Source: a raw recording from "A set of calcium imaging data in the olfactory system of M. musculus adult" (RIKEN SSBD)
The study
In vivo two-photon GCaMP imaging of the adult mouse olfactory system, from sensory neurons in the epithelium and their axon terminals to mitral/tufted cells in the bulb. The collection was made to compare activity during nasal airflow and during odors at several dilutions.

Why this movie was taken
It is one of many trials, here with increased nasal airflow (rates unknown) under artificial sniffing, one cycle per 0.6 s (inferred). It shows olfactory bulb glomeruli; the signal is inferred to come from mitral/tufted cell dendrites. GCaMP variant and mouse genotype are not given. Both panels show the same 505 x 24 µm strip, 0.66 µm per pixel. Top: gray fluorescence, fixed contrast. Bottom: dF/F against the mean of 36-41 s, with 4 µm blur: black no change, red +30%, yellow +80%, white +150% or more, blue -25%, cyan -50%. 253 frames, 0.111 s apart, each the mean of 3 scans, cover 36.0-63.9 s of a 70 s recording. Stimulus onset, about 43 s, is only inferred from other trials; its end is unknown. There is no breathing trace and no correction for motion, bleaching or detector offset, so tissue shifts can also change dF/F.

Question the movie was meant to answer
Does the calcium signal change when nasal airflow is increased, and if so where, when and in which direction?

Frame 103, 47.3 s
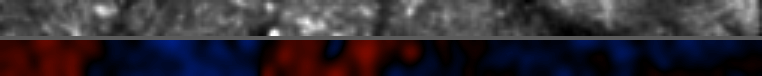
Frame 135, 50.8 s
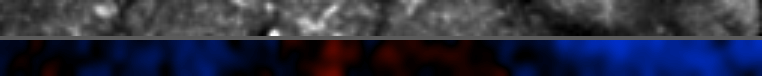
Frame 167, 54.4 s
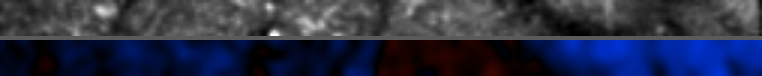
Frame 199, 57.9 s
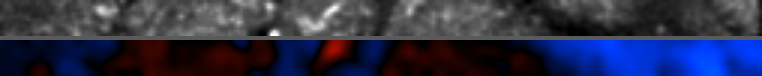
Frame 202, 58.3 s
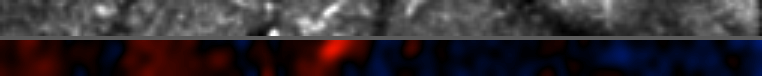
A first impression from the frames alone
One branch is left out of, or falls during, its glomerulus's airflow response, then becomes active as that response runs down. The notes describe the branch's later bursts but not its earlier behavior. From about 44.7 to 48.0 s, and again at 49.5 s, a small hole at or below baseline persists in the excited central domain. It lies where the upper part of the oblique process later brightens, and the process is hard to see in the raw fluorescence then. The same spot dips at 36.8 s inside slightly raised dendrites and is raised at 39.1 and 40.8 s. The branch becomes active near 51-52.4 s and 56-60.3 s, when its surroundings are declining or below baseline. One cell's branch may therefore be weakly driven or inhibited while its glomerulus is excited and active when that drive wanes, for example an inhibited mitral cell among excited tufted cells, or a process from an interneuron or another glomerulus. The hole could instead be return from spontaneous activity during the 36-41 s baseline, or a slow axial shift. The overlap was judged by eye.

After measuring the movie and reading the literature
One branch falls silent while its glomerulus responds
In one airflow trial, a single thin nerve-cell branch that normally flickers on and off by itself was quiet for about four seconds just when the rest of its mouse olfactory-bulb glomerulus was most active, but whether the airflow caused this is untested.

The decisive test, repeating the airflow step on this strip, cannot be run here: there is one branch and one onset. What follows describes that event; its cause is untested.

A glomerulus is often treated as one unit because its output neurons share sensory input. In this trial the central glomerulus brightens at 43.6 s, by about 48%, and falls to +20% by 48 s. One oblique process does not follow. Of 7 bright structures there, 6 rise by 20-36% and this one falls by 12%. The first reader's hole is therefore real and lies on the process. My first ROI came partly from the hole frames, so I redrew it from the odor movie alone; the result held (raw 0.476 to 0.424, flanks 0.307 to 0.379). Shifts are tiny and neighbouring structures do not dim. Averaging scans could not make this dip.

The blue colour misleads, however. The process bursts spontaneously in both trials, including during the 36-41 s reference. In the hole it sits at its own quiet floor (0.101, against 0.114 before onset, k=0.85). Blue means silent, not pushed below rest.

What remains is timing. With the odor-defined ROI the silence lasts 4.2-4.6 s, against at most 1.6 s elsewhere in the trial and 2.6 s in the odor trial, and is the quietest of 15 non-overlapping blocks. Against this, looser thresholds give odor-trial pauses up to 4.8 s, the process was already fading at 42.6-43.3 s, and the extreme of 15 landing on the response is about a 1-in-15 event for a window chosen afterwards. I put suppression at about 60% and a chance pause at 30%.

The second half of the claim, that the branch becomes active because drive wanes, is not supported. It bursts at 51-52 s with the glomerulus still 15-18% up, and is uncorrelated with it outside the response (r=-0.03; odor -0.09). Its sniff modulation is weaker than its neighbours' and no larger than leak could give. Mitral cell, tufted cell, interneuron and passing process cannot be told apart.

The nearest paper I opened, PMC6597857, reports sister-cell diversity and suppression by clean-air inhalation, and notes that seeing suppression depends on baseline activity, as here. PMC5890244 shows sister cells of opposite sign for odors. New here is only a seconds-long pause of one branch inside an airflow-excited glomerulus. The probable source, Iwata et al. 2017, was known only by citation and unreadable. It is a clear single example of a known kind.

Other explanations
Chance pause in spontaneous bursting (about 30%): for, the branch pauses in both trials, was fading before onset, and odor-trial pauses reach 3.6-4.8 s at the loosest threshold; against, none of the other 14 blocks is as quiet.
Baseline artefact (explains the blue sign, not the pause): F0 was taken while the branch was spontaneously active. With a low F0 the core is +16% against flanks +33%. A fall below its own quiet level is not supported.
Axial or lateral shift (under 5%): in-plane shifts stay within 0.3 of a resized pixel; the bright spot and the V-shaped dendrite do not dim; left and right flanks both rise (22%, 26%). A local tilt in depth is not excluded.
Neuropil masking (under 5% as whole cause): raw process intensity falls while flanks rise.
Interneuron, or process from another glomerulus (about 20%, overlapping the first two): in raw traces its sniff-band amplitude is 4.2% of its mean in this trial, against 8.1% in flanks and 9.1% in the V dendrite (odor 2.8, 4.3, 5.4%), and in absolute terms no larger than the flanks, so it may be leak. Identity cannot be told.
Rebound, or activity released as drive wanes: not supported; r=-0.03 outside the response, -0.09 (p=0.68) in the odor trial.

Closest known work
Nearest, PMC6597857 (opened): artificial inhalation with two-photon GCaMP; diverse responses among sister tufted cells of one glomerulus; inhalation-linked suppression also with clean air (21 of 231 sTCs, 2 of 89 MCs); its detection depends on fluctuating baseline activity. Same: suppression under airflow, heterogeneous sisters. Left as new: a seconds-long pause of one spontaneously bursting branch seen inside an airflow-excited glomerulus, n=1.
PMC5890244 (opened): sister M/T cells split about one third each excited, inhibited, unresponsive. Differs: spikes, odor, awake.
PMC6175855 (opened): few output cells respond when one glomerulus is driven; inhibition is hard to see except in spontaneously active cells. Differs: light stimulation.
PMC3578271 (opened): excited and inhibited juxtaglomerular neurons, mostly spontaneously firing. Differs: somata, odor.
PMC13116878 (opened): airflow-dependent basal activity; reports elements of one glomerulus as rather similar, which goes against a discordant branch being common.
PMC3027679 (opened): nasal flow rate and M/T activity in rat; no sister comparison.

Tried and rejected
Withdrawn: the claim that the neuropil-subtracted process holds almost no sniff-band power, because k=0.85 lies near the sniff-band slope and removes that power by design; raw amplitudes replace it. Withdrawn: the 0.4% circular-shift rank, from overlapping windows; replaced by 1 of 15 blocks. Rejected: active drop below quiet at k 0.5-0.85, undecided at k 1-1.2. Rejected: anticorrelation with the glomerulus outside the response. Rejected: in-plane motion. Low local correlation (0.22 air, 0.52 odor; medians 0.90, 0.93) is also found at glomerular borders, where the local reference mixes glomeruli. Processing: display gamma was inverted; averaging 3 scans and the 4 um blur cannot make a branch-shaped dip in the gray panel, but the F0 choice does make it look blue, and the 28 s excerpt limits the sample of pauses. Literature searches: no report found.

